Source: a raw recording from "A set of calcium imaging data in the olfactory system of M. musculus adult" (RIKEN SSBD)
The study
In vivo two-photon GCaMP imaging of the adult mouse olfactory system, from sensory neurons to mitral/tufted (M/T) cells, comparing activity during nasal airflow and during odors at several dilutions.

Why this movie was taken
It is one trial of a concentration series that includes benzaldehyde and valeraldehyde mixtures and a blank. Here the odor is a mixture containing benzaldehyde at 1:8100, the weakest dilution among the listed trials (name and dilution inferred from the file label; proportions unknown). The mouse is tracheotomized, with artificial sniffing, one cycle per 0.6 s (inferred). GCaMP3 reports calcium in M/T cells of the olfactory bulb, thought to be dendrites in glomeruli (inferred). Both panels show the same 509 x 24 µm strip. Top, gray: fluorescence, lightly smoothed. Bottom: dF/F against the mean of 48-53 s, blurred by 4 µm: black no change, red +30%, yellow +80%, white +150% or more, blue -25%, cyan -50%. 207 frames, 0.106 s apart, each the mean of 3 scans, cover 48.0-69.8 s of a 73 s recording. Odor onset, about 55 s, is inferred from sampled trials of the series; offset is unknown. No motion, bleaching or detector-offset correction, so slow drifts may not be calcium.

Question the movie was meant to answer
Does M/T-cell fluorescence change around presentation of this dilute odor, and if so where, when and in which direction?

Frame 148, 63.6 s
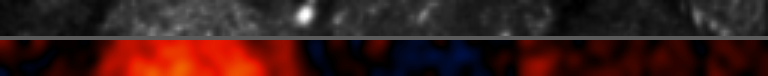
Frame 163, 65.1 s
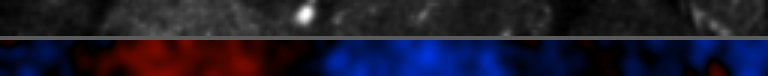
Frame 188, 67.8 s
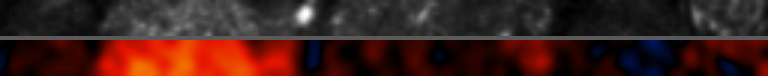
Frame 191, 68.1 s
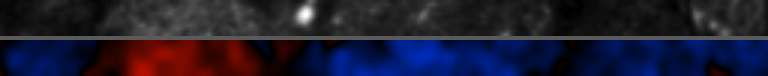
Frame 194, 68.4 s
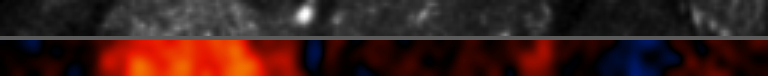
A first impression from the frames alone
Delayed, self-sustaining reactivation after the odor response collapses, with a raised response to each sniff. Seen: calcium falls to about 5% below rest at 62.2 s. It then builds over three sniffs (about 11, 22 and 31%) and keeps pulsing at about 25-35% for at least 6 s without fading, on a floor near 10%. Before odor these tufts swung about half as much as the central neuropil; afterwards they swing more (about 18% versus 14% of their own fluorescence). The dim glomerulus, strongly active during odor, does not reactivate. Earlier notes report it absent in the blank and present at 1:2700. Inference: a non-fading, sniff-locked after-response fits a lasting rise in the tufts' gain to airflow, or release of sensory terminals or tufts from inhibition. It fits clearing residual odor less well. An effect of odor history on airflow responses is not explained by the background.

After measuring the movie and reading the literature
Smell response restarts after odor ends; perhaps leftover odor
After a faint smell ends, activity in one relay station of a mouse's olfactory bulb drops to rest, then returns within about two seconds and pulses with each artificial sniff until the record stops some seven seconds later; this was clear in 2 of 4 odor trials in one mouse, and leftover odor reaching the nose is the likeliest but untested cause.

What is untested comes first. No valve, airflow or photoionization record exists, so the cause cannot be decided here. All five trials are from one mouse, with one blank.

What is seen: in 2 of 4 odor trials, both weak benzaldehyde mixtures, calcium in the first-responding glomerulus falls at about 61 s and then returns. At 1:8100 it goes from about 80% to 1% above rest and back to 30-40% until the record ends; at 1:2700 it stops falling near 40%, rises to 72% and fades. Rebounds of 33 and 21% exceed every pre-odor value (maximum 4%); the blank gives -3%. After benzaldehyde 1:100 there is no return above rest, and after valeraldehyde 1:100 a late rise is mixed with a field-wide one.

Could processing have made it? The traces come from a lossy gray panel, three-scan averages, a strip average and a 48-69.8 s excerpt. None of these would create a glomerulus-shaped return absent in the blank. In-plane motion is at most 0.1 px in window averages. Sampling at 0.106 s blurs each sniff, and an undersubtracted detector offset can distort percentages. Axial motion is untested, and the excerpt hides how long the plateau lasts.

The sniff swing doubles from 13 to 25-27% of own fluorescence, but it was already 26% in odor. The profile resembles the first 0.4 s of the odor response (r 0.93, 0.97), also without the main glomerulus (0.75, 0.87). At 1:100 the dim glomerulus clearly outlasts the pulse, dipping and rebounding in 2 of 2 trials. These favor odor lingering after a brief delivery gap, about 55%. The blank also drives the dim glomerulus to +101%, so its later silence does not exclude weak residual odor.

Against this reading: the dim glomerulus shows no dip and rebound in the other three trials; at 1:100 the after-profile follows the sustained response instead; the profile match weakens with a 1 s window or late in the record; the plateau at 1:8100 does not fade; sniff phase was uninformative. A circuit or receptor after-effect keeps about 27%, recovery from desensitization about 12%.

The nearest paper opened, PMC13066794, reports persistent odor-specific OFF responses in these dendrites, anticorrelated with ON responses. Only the fall-then-return with doubled sniff swing is left as new. The source paper was not found. A photoionization trace at the nostril with clean-air replacement would decide.

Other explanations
1. Circuit or receptor after-effect (raised gain to airflow, release from inhibition, persistent tufted-cell firing), about 27%. For: concentrated in G1 and two patches, absent in 1 of 1 blank, rhythm intact, no fade at 1:8100, no rebound of dim in the same trials. The blank raised G1 by 43% with a swing of only 16%, so swing does not simply follow mean level and the doubled swing is a real odor-related change, which either reading can use. Against: it has the swing and early profile of the odor response itself; none above rest after benzaldehyde 1:100; G1's swing is 15% in the next file's baseline (interval unknown).
2. Recovery of G1's sensory or M/T cells from desensitization while odor lingers, about 12%. For: at 1:100 G1 collapses during odor while dim stays high, and in valeraldehyde it climbs again. Against: at 1:8100 G1 was still at 76% when it fell at 61 s, together with the small, right and left regions; dim fell more slowly, which I earlier overlooked.
3. Valve or airflow step alone, about 4%: 0 of 1 blank shows it after the pulse.
4. Motion, focus, bleaching, offset, about 2%: no matching in-plane motion, sharp borders, neighbors flat or negative; axial shift untested.

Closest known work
Nearest opened: PMC13066794 (passages): odor-specific OFF responses in mouse M/T glomerular dendrites; odor still decodable through the 50 s interval, offset verified by photoionization. Same: cell type, compartment, duration of seconds. Differs: awake GCaMP6f mice; OFF pattern anticorrelated with ON, here positively correlated with onset in 2 of 4 trials. Left as new: only the fall-then-return form with doubled sniff swing, cause untested.
Patterson et al 2013 PNAS (odor afterimage): seen as a reference in PMC13066794, not found by search, not opened.
PMC6397952 (passages): M/T cells signal concentration steps; no such return in passages read.
PMC4585128 (passages): prolonged odor lowers later glomerular responses for minutes, opposite to a gain rise.
PMC5719977 (passages): adaptation to background odor.
PMC7335155 (opened, no matching passage).
PMC3578271, PMC7378796: abstracts only.

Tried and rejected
- Sniff phase: G1 relative to center +57, -27, +26/+15 ms at 1:8100; +15, -73, +5/+15 ms at 1:2700. The reference itself shifts, so it does not separate explanations.
- Missed sniff cycle as cause of the trough: not supported, rhythm and center amplitude continuous.
- In-plane motion: not supported in the main movie; the two 1:100 movies drift 1.8-1.9 px late.
- Dip shared by all regions and trials: tested and not general.
- Within-G1 fine pattern as a fingerprint: not specific, the blank gives similar values.
- Simple steady washout: does not give trough and rise without an added gap.
- 'Non-fading' as evidence against residual odor: weak, since 1:2700 fades, the baseline drifts and the excerpt ends at 69.8 s.

